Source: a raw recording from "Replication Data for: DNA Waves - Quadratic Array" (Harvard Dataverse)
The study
Cell-free polymer biophysics. Solutions of purified, fluorescently stained DNA are driven by pressure through a microfluidic channel holding a square array of fixed micropillars (about 18 µm pitch) and filmed. DNA length (1 to about 166 kbp), concentration, buffer and pressure vary between recordings. Nothing is alive or enzymatically active.

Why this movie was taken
It is one of the recordings covering different conditions; companion movies of the same solution use 2000 and 1500 mbar. Here phage lambda DNA (48.5 kbp), 50 ng/µL in 0.13x TE, is driven at a nominal 3000 mbar; when pressure was switched on or off is unknown. Single panel, widefield fluorescence, 10x, mid-array (inferred from file name). Grey is DNA-bound dye (YOYO-1 per the paper); brightness roughly follows local DNA amount and illumination. Pillars and walls are dark; single molecules are not resolved. About 1.60 µm/pixel (inferred). 225 consecutive raw frames, 21.0 ms apart (19 ms exposure), 12.63 to 17.35 s into a 30 s recording. One fixed contrast, gamma 0.8; brightness is not comparable between movies. Flow direction along the channel is not recorded, and fluid can pass several pillars between frames.

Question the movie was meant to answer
How is the DNA distributed among the pillars at this pressure, and does that distribution change over time or stay uniform?

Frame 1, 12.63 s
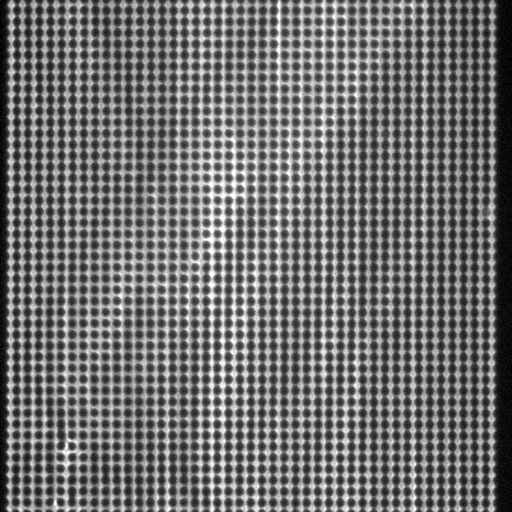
This is a purified polymer solution forced through a fixed lattice: phage lambda DNA, stained with YOYO-1, threading between micropillars parallel to the channel's two side walls. At rest each 48.5 kbp molecule is a coil about a micrometre across, with a contour of at least 16 µm, close to the pillar pitch. In related work with concentrated buffer, lambda DNA overlaps at about 100 ng/µL [PMC10893274]; 50 ng/µL is about half that, but the low salt should swell the coils, so they are probably close to overlap. Each pillar squeezes and then releases the fluid, so DNA can be stretched repeatedly faster than it relaxes. In other polymer solutions, the resulting elastic stress can make flow unstable even without inertia. The movie asks whether that happens here, and whether DNA stays evenly spread.

Already the DNA is unevenly distributed. Near the right wall it is mostly confined to open lanes along the flow axis, leaving the gaps between successive pillars in a column poor in DNA. In oblique bands running from lower left toward upper centre, DNA also fills those sheltered gaps, and several lanes there are brighter, suggesting local enrichment that crosses many pillar rows at an angle to the channel. One frame cannot show whether these bands travel, or whether uneven illumination or partial blockage, perhaps at the bright cross near the lower left, contributes.

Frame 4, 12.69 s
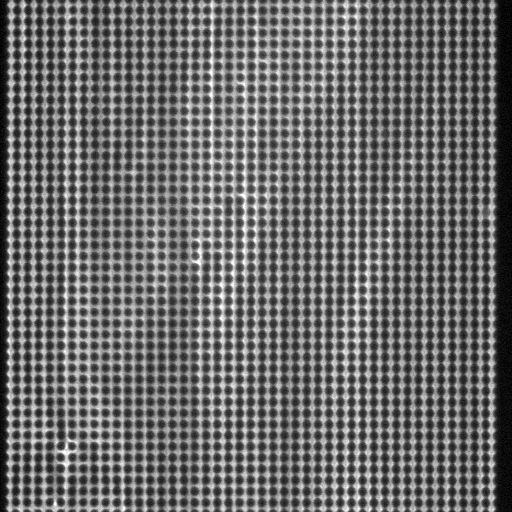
The DNA distribution is unsteady and already moving: over about 60 ms the main band shifts away from the right wall by about three pillar columns, equivalent to roughly 2 mm/s up the lanes, while the solution reshuffles which lanes and sheltered gaps are enriched. The strongly enriched lanes at mid-array lose much of their excess, DNA thins in a patch left of centre, and a second oblique band right of centre strengthens, with DNA spilling into gaps between successive pillars. The main band keeps roughly its tilt while its bright lanes change from frame to frame, so uneven illumination alone cannot explain it.

Lambda coils in dilute solution take around 0.1 s to relax, and crowded coils probably longer, so stretched molecules likely carry tension past many pillars. That would fit elastic stress diverting fluid sideways, though neither molecular stretch nor velocity is visible here.

By contrast, the cross near the lower left stays in place, probably DNA or debris caught on pillars. DNA also stays concentrated around one pillar near the band's left edge, perhaps another snag.

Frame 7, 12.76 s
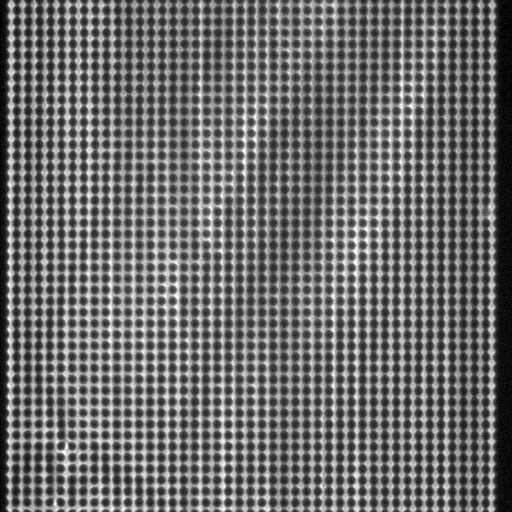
The second oblique band, nearer the right wall, becomes a full DNA-enriched stripe. Over about 60 ms its upper end extends across many pillar rows while its lower part shifts sideways, away from that wall. Those changes suit a wave carried upward along the lanes at about 2.5 mm/s, though a band partly filling in place could add to them.

Between the two bands, DNA thins into a parallel depleted stripe, emptying sheltered gaps that were filled near upper centre. The thin patch left of centre refills. Enriched and depleted stripes thus appear side by side, as expected if DNA is redistributed rather than the whole field brightening. Probably the stretched, entangled coils hold tension across neighbouring lanes, coordinating sideways flow over distances far beyond one molecule.

The halo I suggested was a snag has faded, but a few frames cannot tell a passing concentration from a fixed snag that shows only at times. The cross persists at about the same brightness.

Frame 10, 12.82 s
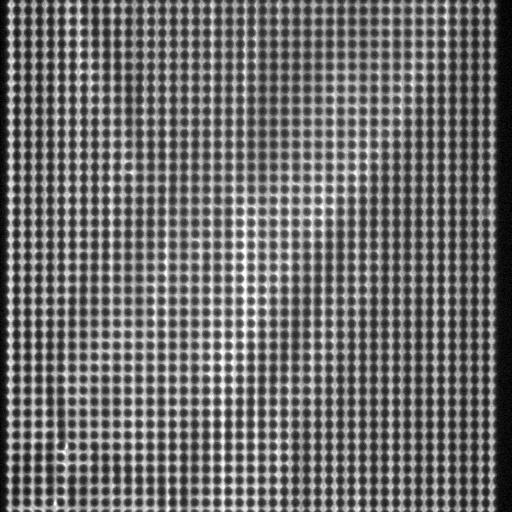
The second band now behaves like a travelling concentration wave. In each of three successive 21 ms steps it shifts away from the right wall, equivalent to moving up the lanes at roughly 3 mm/s in its central part and about 2 mm/s in its upper part. Each step is only a small fraction of the spacing between bands, so a real wave is now likelier than filling in place or aliasing. The DNA need not move at that speed, since the wave can pass through it.

Sheltered gaps fill as the band arrives and empty behind it, where DNA is again confined to the lanes. The depleted stripe ahead is overtaken from below, its remnant retreating upward. The first band fades and breaks up.

The travelling band is not rigid: its upper part lags, so it leans over and broadens into a mid-array stripe. Probably stretched coils release stress unevenly between lanes, so neighbouring lanes fall out of step. The cross stays put.

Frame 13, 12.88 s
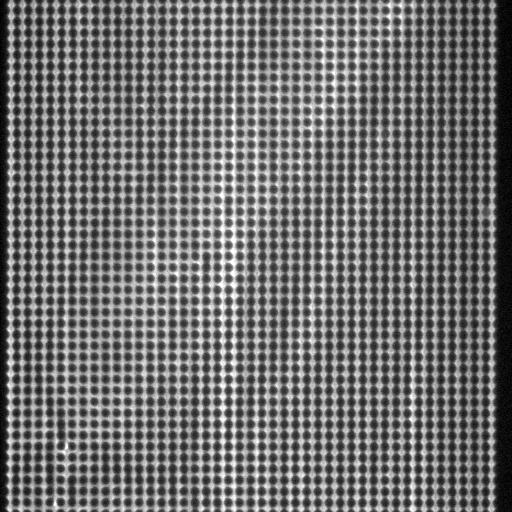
The concentration wave keeps travelling up the lanes, and the upper arm that lagged before now nearly keeps pace. Over the three 21 ms steps the front shifts away from the right wall by about five or six pillar columns in total, equivalent to roughly 2.5 mm/s along the lanes. The wave is therefore fairly steady in speed, even though its parts move unevenly.

As the front passes, DNA refills the sheltered gaps of the depleted stripe near upper centre, while behind it, right of centre, DNA returns to the open lanes. The most enriched mid-array lanes shift sideways by only one or two, so DNA excess persists in a lane-aligned trunk. A weaker strand of filled gaps follows in the same direction, suggesting repeated waves.

Probably stretched coils build and release tension as each wave passes, but a pattern simply carried by the flow could look alike. The snagged cross remains.

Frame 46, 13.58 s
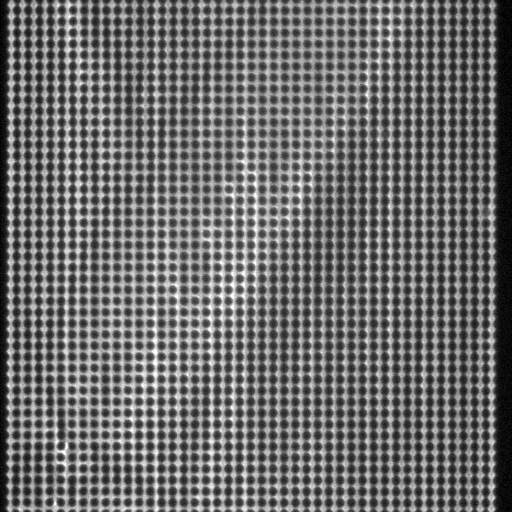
The DNA keeps redistributing in recurring waves, so the pattern is neither a start-up transient nor a fixed unevenness. Bands of similar tilt kept arriving from the right-wall side and sweeping up the lanes. The latest took roughly a quarter second to bring the array back to a similar state, though its details differed each time. It moved at a little over 2 mm/s, close to the earlier waves.

The band is now asymmetric. DNA fills sheltered gaps across upper centre, while toward the right wall it reverts to open lanes at a sharp oblique edge. The excess lies along that edge instead of in the straight mid-array trunk. Probably tension accumulates across many lanes and then releases abruptly, but velocity would be needed to test this.

A small DNA-rich hook left of centre stayed put as bands passed, then faded. It marks pillars that were also enriched earlier, so it may be a lasting snag that shows only at times. The cross persists, its brightness fluctuating without a trend.

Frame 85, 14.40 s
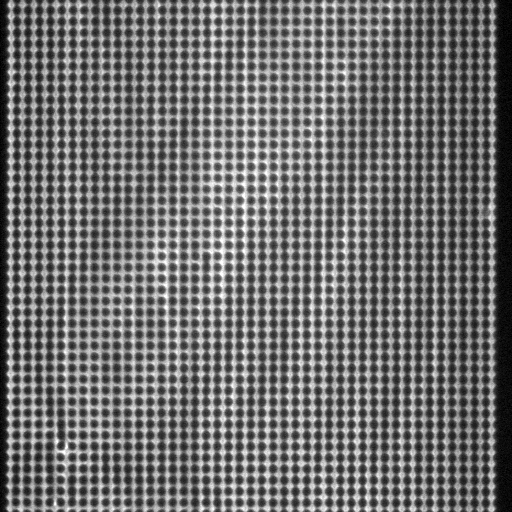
The DNA waves are sustained, but their rhythm is only loose. Several more passed, and the array returned to the same kind of state: a tilted band with filled sheltered gaps from lower left toward upper centre, DNA confined to lanes near the right wall, and a faint successor already forming between them.

The latest wave began as a thin, lane-confined strand, then brightened, filled gaps and broadened as it swept away from the right wall, while its predecessor faded at upper centre. This latest turn took about 0.2 s, while others since the previous view took up to about 0.3 s or more. The bands move at about 2.6 mm/s along the lanes. Left of centre, weaker DNA fluctuations shift the opposite way, also toward mid-array, as a mirrored pattern moving up the lanes would.

The recurrence time lies between the coils' likely relaxation time in dilute solution and the 1.43 s used for lambda DNA in a related array [PMC10603618], so waves may be paced by tension building and relaxing, though this is a guess. The cross persists, with a DNA-poor streak directly above it, suggesting a snag that locally blocks supply.

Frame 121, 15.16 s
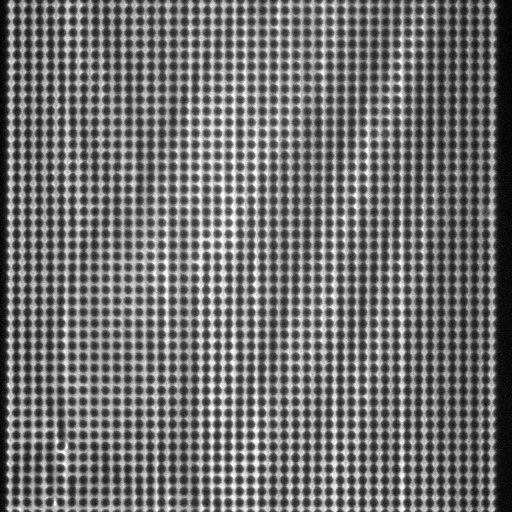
The DNA keeps cycling through the same kinds of state, with no sign of settling or homogenising, and the rhythm stays loose. In the latest quarter second, a narrow, strongly enriched band swept away from the right wall at roughly 3 mm/s along the lanes, breaking up as it went. Its successor began as a lane-confined strand, then slowed to about 2 mm/s and spread into one broad band with a sharp edge, leaving DNA nearly all in open lanes toward the wall. Only then did a new strand form there, now separated from the broad band by a DNA-poor stripe.

Spacing and speed thus vary from wave to wave. Perhaps each wave inherits DNA stretched to a different degree by the last, though pressure fluctuations could also contribute.

The cross and the poor streak above it persist. The small hook left of centre repeatedly brightens around the same few pillars, so it is probably a lasting snag, visible somewhat more often when enriched solution passes.

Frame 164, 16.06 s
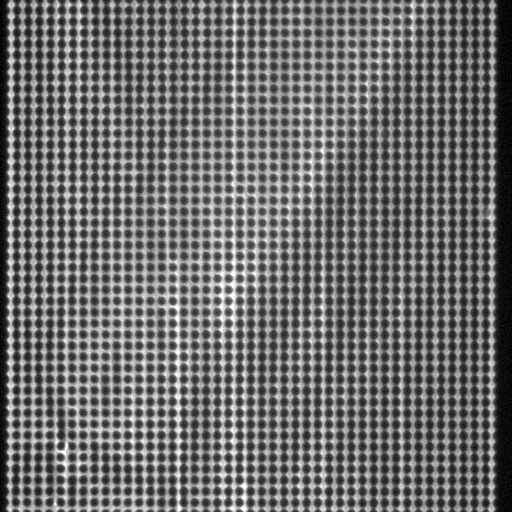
The DNA is still cycling without settling. The latest turn took about a quarter second and returned the array to one broad band, its sheltered gaps filled and its sharp oblique edge facing lane-confined DNA toward the right wall. In between, that band steepened, narrowed into bright lanes and faded toward upper centre, while a thin successor near the wall strengthened, filled gaps and spread. The two-band state at 15.16 s therefore looks like a phase of this cycle, and the slowing and broadening I read as irregularity is probably part of it too.

The new edge leaned over while advancing at roughly 2 mm/s along the lanes. Perhaps stretched coils push flow sideways until tension is relieved, letting DNA refill the gaps.

A long lane left of centre brightened within one 21 ms step, ending in a hook where DNA seems to turn sideways. This is lower than the earlier hook, so some hooks may mark diverted flow and not snags. The cross and its DNA-poor streak persist.

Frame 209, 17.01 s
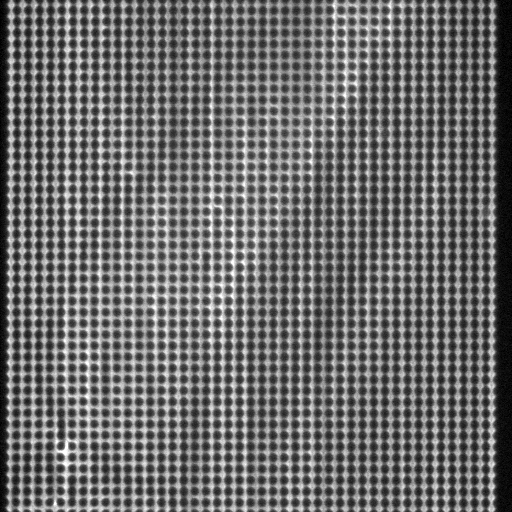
The array is in the same statistically steady state as a second ago: DNA stays unevenly spread and keeps redistributing, without drifting toward uniformity or blockage. It has again returned to one broad, sharp-edged band over DNA-filled gaps, with DNA confined to open lanes toward the right wall, though the excess is milder now.

The latest quarter second carried closely spaced bands, only about nine pillar columns apart at one stage. One moved up the lanes at roughly 3 mm/s and apparently merged with its predecessor's remnant; the next began as a lane-confined strand, then filled gaps and broadened. These two reached the same place about 0.13 s apart, so the quarter-second recurrence I treated as one wave can contain about two. Perhaps the solution alternates between strong and weak waves because the coils only partly relax between them, but molecular stretch is not visible.

The upper-left hook brightens repeatedly around the same pillar, favouring a lasting snag there, whereas the lower hook is gone, fitting diverted flow. The cross and its streak persist.

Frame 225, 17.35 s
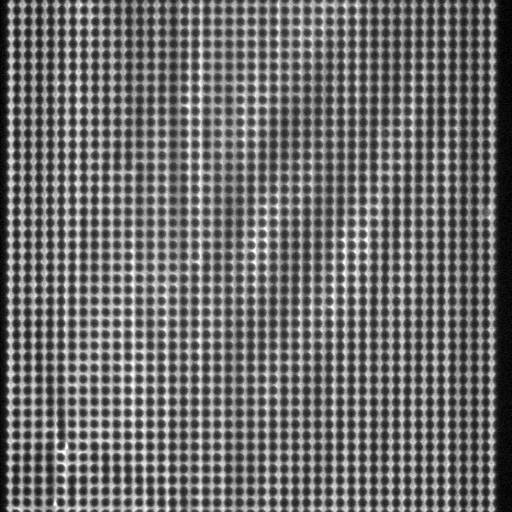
The DNA has just completed a strong wave, which then broke into weaker strands. The band that formed toward the right wall merged with much of its predecessor's remnant, filled the sheltered gaps and left a bright lane-aligned trunk. Its trailing edge moved up the lanes at about 2 mm/s for roughly 0.2 s, then narrowed and sharpened. Within about 40 ms it gave way to three short strands some six to eight pillar columns apart, separated by lane-confined, DNA-poor stripes.

Strong and weak waves therefore do not strictly alternate, as I suggested: here one broad wave dominated, then several weak ones appeared. Probably stretched coils released tension unevenly once the large wave passed, though pressure noise remains possible.

The cross and its streak persist. Across 4.7 s, DNA at this nominal pressure is banded, never uniform; it recurs with variable timing and shows no lasting drift. Elastic instability fits, but molecular stretch and velocity were not measured.

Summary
Pressure drives lambda DNA coils between pillars that repeatedly squeeze and release them. Stretched, crowded coils probably store elastic tension over many pillar pitches, which could divert flow sideways and collect DNA into bands; neither stretch nor velocity was measured. At 12.63 s the DNA already formed oblique bands, with sheltered gaps between successive pillars filled inside them and DNA mostly confined to open lanes near the right wall. The bands were already moving away from that wall by 12.69 s, and throughout the movie they travelled at about 2.5 mm/s up the lanes (mostly 2–3 mm/s). Similar bands kept arriving: thin strands brightened, filled gaps, broadened and faded. At 13.58 and 16.06 s the array had returned to one broad, sharp-edged band; by 17.35 s it had split into short strands. Gaps filled and emptied throughout, typically every quarter second but at irregular intervals of roughly 0.1–0.4 s, without a lasting trend. Left of centre, weaker fluctuations moved the opposite way, also toward mid-array.

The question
The movie answers clearly for its 4.7 s window: DNA is unevenly distributed in oblique travelling bands, and this pattern changes continually while its overall character persists. The frames at 12.63, 13.58 and 16.06 s show broad bands, 12.82 s the moving second band, and 17.35 s the fragmented state. The kymograph confirms recurrence without settling. Beside the right wall, DNA stays mostly lane-confined and steadier. Companion recordings of what appears to be the same field at 2000 and 1500 mbar show bands of the same tilt, but slower (about 1.7 and 1.3–1.7 mm/s) and recurring less often (about 0.4 and 0.6 s), so the waves quicken with pressure. The cause is answered only partly. Elastic instability fits, and similar waves of lambda DNA in square pillar arrays are attributed to it [PMC10893274], but pressure noise and simple carriage of bands by the flow remain possible here. Start-up and absolute concentration cannot be judged from this recording.

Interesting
1. Sheltered gaps switch rapidly between DNA-poor and DNA-filled, often over many neighbouring pillars (kymograph). In related square arrays at higher DNA concentration, DNA-depleted vortices form in these gaps and repeatedly accumulate and shed DNA [PMC10893274]; the same may happen here. I am confident of the switching, less so of the mechanism. High-speed tracer velocimetry with sparsely labelled DNA would show whether flow enters the gaps and molecules stretch there.

2. The dominant bands keep one handedness, leaning from lower left to upper right, although round pillars elsewhere gave both mirrored tilts equally often [PMC10603618]. The tilt is the same at all three pressures, and at 1500 mbar the cross is absent, so the cross does not set it. The weaker opposite motion left of centre suggests a lopsided V of mirrored waves. Slight misalignment, an upstream disturbance or a symmetry broken once at start-up could favour one arm. I am confident of the tilt, unsure of its cause. Repeated starts, reversed flow and a mirrored or replacement device would separate these.

3. The cross persists at the lower left with a streak above it carrying about a quarter less signal than its surroundings, though its shape and brightness vary. It is present at 2000 mbar but not at 1500 mbar, so it is a deposit and not part of the array; tangled DNA or debris may locally block supply. Another small excess, around one pillar left of centre, appears at all three pressures and is probably fixed to the array. The association of cross and streak is clear; the blockage is probable. Flow reversal, flushing or DNase digestion could test whether it is DNA, and whether removing it restores the streak or alters the waves.

